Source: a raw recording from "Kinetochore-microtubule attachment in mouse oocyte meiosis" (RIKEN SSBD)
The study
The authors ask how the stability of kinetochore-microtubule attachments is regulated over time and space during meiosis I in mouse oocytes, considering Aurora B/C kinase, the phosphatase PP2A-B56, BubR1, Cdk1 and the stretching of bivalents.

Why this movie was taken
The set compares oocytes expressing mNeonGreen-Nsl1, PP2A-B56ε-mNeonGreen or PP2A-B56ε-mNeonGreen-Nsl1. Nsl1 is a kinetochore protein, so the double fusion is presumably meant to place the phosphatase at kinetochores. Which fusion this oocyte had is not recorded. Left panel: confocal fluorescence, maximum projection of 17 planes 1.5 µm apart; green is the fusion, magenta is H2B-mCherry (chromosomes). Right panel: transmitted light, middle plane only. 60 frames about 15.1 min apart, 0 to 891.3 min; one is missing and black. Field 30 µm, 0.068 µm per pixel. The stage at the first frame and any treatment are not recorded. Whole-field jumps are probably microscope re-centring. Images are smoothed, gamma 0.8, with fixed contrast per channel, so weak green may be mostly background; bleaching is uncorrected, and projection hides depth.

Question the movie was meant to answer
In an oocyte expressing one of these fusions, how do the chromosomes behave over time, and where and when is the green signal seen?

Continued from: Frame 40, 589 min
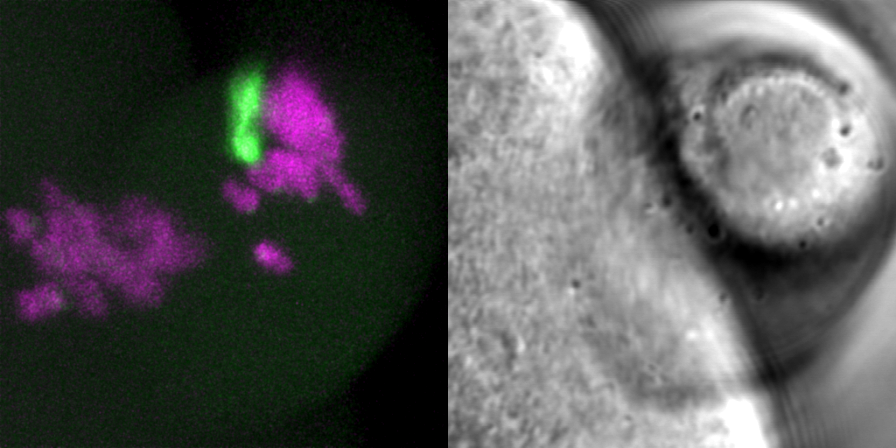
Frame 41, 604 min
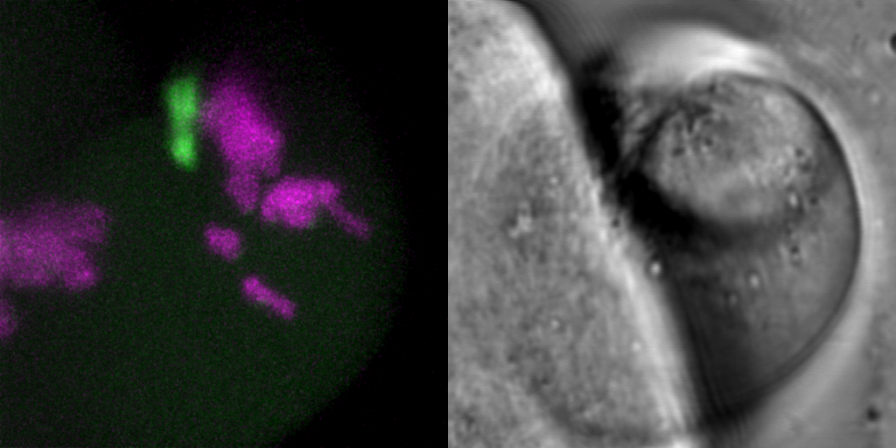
The polar body is still losing its anaphase arrangement, its condensed chromosomes separating again without organising into a plate. The H2B-mCherry mass beside the midbody splits: its upper part stays in place, while a lower clump and two single bodies move about 3-5 µm farther away. The midbody keeps nearly the same size and edge-on angle, so tilt is a weaker explanation than before, and my earlier dispersal reading gains support. Loss of microtubule anchorage is probable, but flow or pressure from the refractile body inside the polar body could also move them.

The fusion at the midbody dims and pinches into two lobes along a still 6 by 2 µm bar. This could be a ring seen edge-on, or early loss of the fusion; bleaching or depth could contribute. A smooth contour and a continuous-looking interface now separate polar body from oocyte, fitting deep cleavage, though the persistent midbody leaves abscission unproven.

The oocyte's set lies about 2.5 µm farther from the midbody and looks narrower, but is cut off by the field, so meiosis II alignment cannot be judged.

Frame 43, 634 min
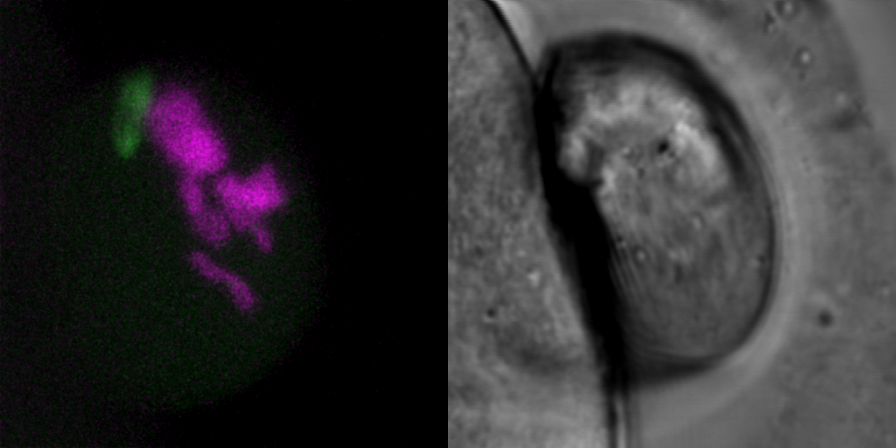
The midbody keeps its size but is probably starting to lose the fusion. At 619 minutes it is an ellipse about 6 by 2.5 µm with brighter edges and a weaker centre. This favours a ring or hollow bundle seen obliquely, so my "pinches into two lobes" at 604 was probably only its edge-on profile. By 634 minutes it is clearly dimmer, while the polar body's H2B-mCherry stays bright. Microtubule turnover or release of the fusion could explain this, but the diffuse fusion signal fades too, so bleaching or depth may contribute.

The polar-body chromosomes have stopped dispersing: the main clump, side clump and distal rod keep nearly the same distances from the midbody. A small body joins the central strand, and the rod lengthens from about 4.5 to 6 µm, perhaps two chromosomes sliding apart or one tilting. None decondenses or forms a plate.

The near edge of the oocyte's set lies about 3 µm farther from the midbody by 619 minutes, continuing its retreat or compaction, then leaves the field. A sharp cleft now separates the two cells, but abscission remains unproven.

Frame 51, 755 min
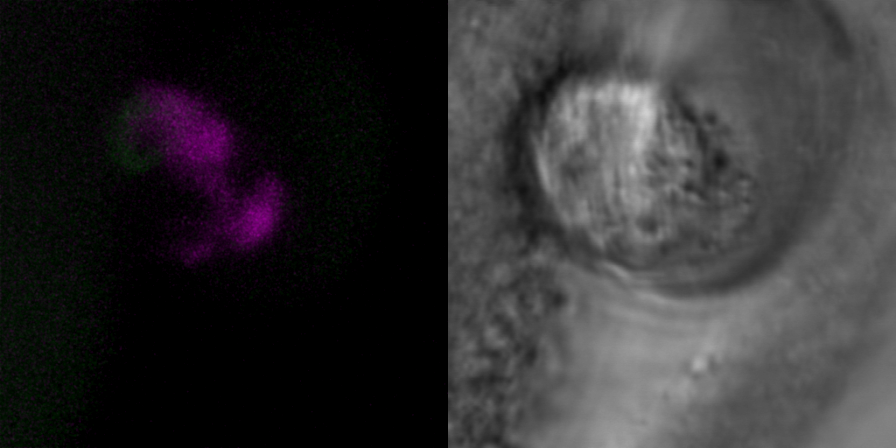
The midbody is probably giving up most of its fusion, as expected when its microtubules disassemble late in cytokinesis. The already dimmed bar at 650 minutes is a broader, fainter cap by 680, and at 740-755 only a faint but complete ring, about 6 by 4 µm, around a dark centre. H2B-mCherry also dims and blurs, so greater depth, scattering or bleaching contributes, but the fusion fades more. The open face makes a ring or hollow bundle the best reading; other mouse oocytes keep a ring-marked midbody remnant between egg and polar body after abscission (PMC10654508).

The polar body's diffuse fusion also falls, from about equal to the oocyte's at 650 minutes to less than half by 740-755. Depth may add to this, but such divergence suggests that the two cytoplasms no longer mix.

The polar-body chromosomes remain in two main clumps without forming a plate. The distal rod swings round by 680 and then joins the side clump as a tail, ending its isolation; the gap between the clumps closes by 740. Rolling of the polar body could produce much of this in projection. Softer chromatin outlines could mean early decondensation, but blur explains them equally well.

The oocyte's meiosis II set cannot be followed, and abscission is suggested but unproven.

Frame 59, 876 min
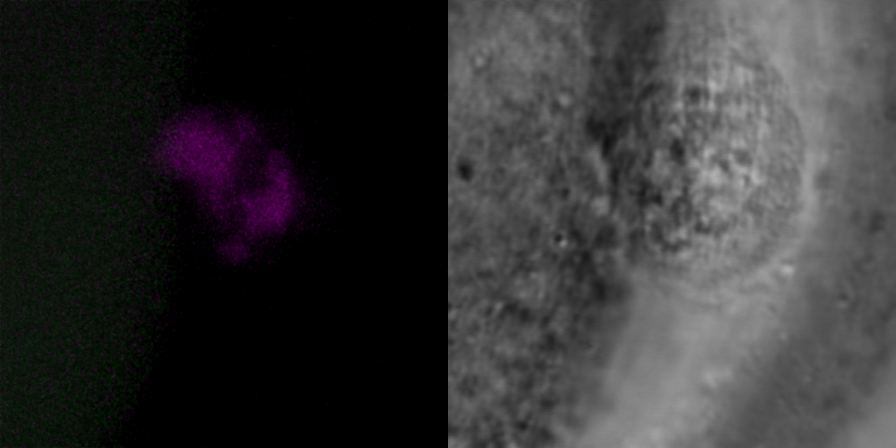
The first polar body has probably ruptured and begun to degenerate, most likely between 831 and 846 minutes. Until then a smooth sphere about 21-22 µm across holds a faint diffuse fusion signal that follows its outline. Its outer edge moves about 3 µm farther from the chromosomes between 770 and 831 minutes, which could mean swelling beforehand, or tilting. By 846 it is replaced by a granular body roughly 13 by 16 µm around the chromosomes, and that signal is gone, while the oocyte's remains unchanged. This fits membrane failure, with soluble fusion escaping and chromatin-bound H2B-mCherry staying behind, dimmer. The smooth sphere was therefore the polar body itself.

The fusion-marked midbody persists as a faint ring to 816 minutes, shows two spots about 4 µm apart at 831, perhaps its remnants, then disappears. The oocyte's retained fusion and cytoplasm suggest it was already sealed off, indirectly supporting abscission.

Sharper views at 831 show irregular clumps with a small outlying body, arguing against nuclear reformation. The clumps then draw slightly closer, perhaps through shrinkage or rotation. The oocyte's own chromosomes remain unseen.

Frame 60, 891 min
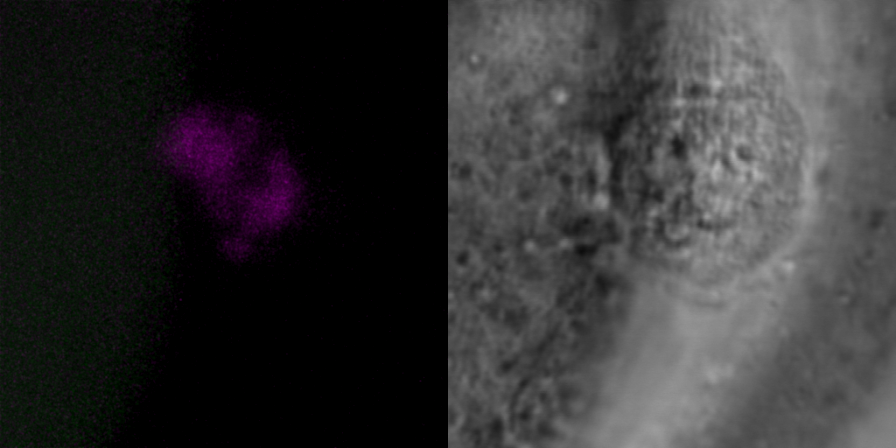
The polar body has settled into an inert remnant, and the oocyte beside it still looks alive. The remnant keeps its roughly 13 by 16 µm outline, and several coarse granules inside it hold their positions. Its H2B-mCherry clumps and small outlying body are unchanged, spanning about 9 by 10 µm, so the collapse was largely over by 861 minutes and no nucleus is reforming. In the oocyte, by contrast, granules appear, vanish or change contrast over the same 15 minutes, which suggests moving organelles, though a slight focus change could add to this.

The oocyte's diffuse fusion signal still stops at its boundary with the remnant. This retention fits a sealed oocyte and continues to support completed abscission, without showing it directly. No midbody or kinetochore signal returns. The oocyte's own chromosomes remain out of view, so the movie ends without showing whether it reached metaphase II.

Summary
Meiosis I separates homologous chromosomes using a spindle that captures kinetochores, then discards one set into a polar body. Here the nucleus, which first kept the diffuse fusion out, broke down around 30-45 minutes: the fusion flooded in and the chromatin shell around the nucleolus condensed. Bivalents individualised by about 121 minutes and kept changing neighbours until about 166, probably through weak, short-lived microtubule contacts. From 196 to 287 minutes they formed a belt and stretched along one axis, implying a bipolar spindle, although microtubules were not labelled. Meanwhile the fusion built up at kinetochores. Outlying bivalents were drawn in over the next two hours, but one was still off the plate at 423. By 453 minutes the sets had separated and a polar body was forming. The fusion then marked the central spindle and a midbody that lasted for hours, ending as a faint ring. The polar-body chromosomes stayed condensed and disordered until this cell probably ruptured between 831 and 846 minutes. The oocyte's own chromosomes were last seen around 619 minutes, so metaphase II was not seen.

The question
The movie answers this well for one oocyte. Chromosome behaviour is clear: dispersal (91-166 minutes), stretching before full alignment (287-393) and anaphase between 423 and 453. The fusion is cytoplasmic before nuclear breakdown. Faint kinetochore foci emerge at 106-121 minutes, number about 40 by 166 as expected for 20 bivalents, mark opposite tips of rods by 287, and strengthen to 423, with a weaker coat along the chromosomes. At anaphase they fall to about 40% of their contrast, nearly vanish by 499, and partly return at 514-589. The midzone is marked at 453 and the midbody is bright from 468, fading from about 604. Midzone and chromosome-arm signal argue for a fusion containing PP2A-B56ε. Whether Nsl1 is also present stays open: slow recruitment and loss at anaphase suit the phosphatase alone, but another oocyte of the set shows early, distinct kinetochore foci that persist into anaphase as well as a midzone. Slow recruitment could also be slow expression. With one oocyte of unknown construct, the movie cannot show whether the fusion changed attachment stability or timing.

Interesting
1. Anaphase followed a frame with one bivalent about 8-9 µm off the plate. Its two fusion foci faced opposite ways along the axis, so it may have been attached to both poles and invisible to the checkpoint; other work reports that rare misaligned bivalents do not affect the first division (PMC3898714). It may also have aligned unseen within 30 minutes. I am fairly sure it was misaligned at 423, unsure of its attachments. Faster imaging with Mad2 and securin reporters would test this.

2. The midbody fusion kept a width near 6 µm from 468 to 816 minutes and finally showed an open ring. Mouse oocytes are known to keep a midbody remnant between egg and polar body after abscission (PMC10654508), so persistence need not mean stalled division. I am fairly sure of the ring, unsure of abscission time. Tubulin, MKLP1 and membrane imaging in 3D, plus photobleaching across the bridge, would test it.

3. The polar body's diffuse fusion fell to under half the oocyte's from 650 to 755 minutes and disappeared at its collapse, while the oocyte kept its own. This suggests abscission came first and that the polar body was fragile, perhaps through normal degeneration or light damage. I am fairly sure of the collapse, unsure of its cause. Membrane-integrity and caspase reporters, with reduced-light and uninjected controls, would help.

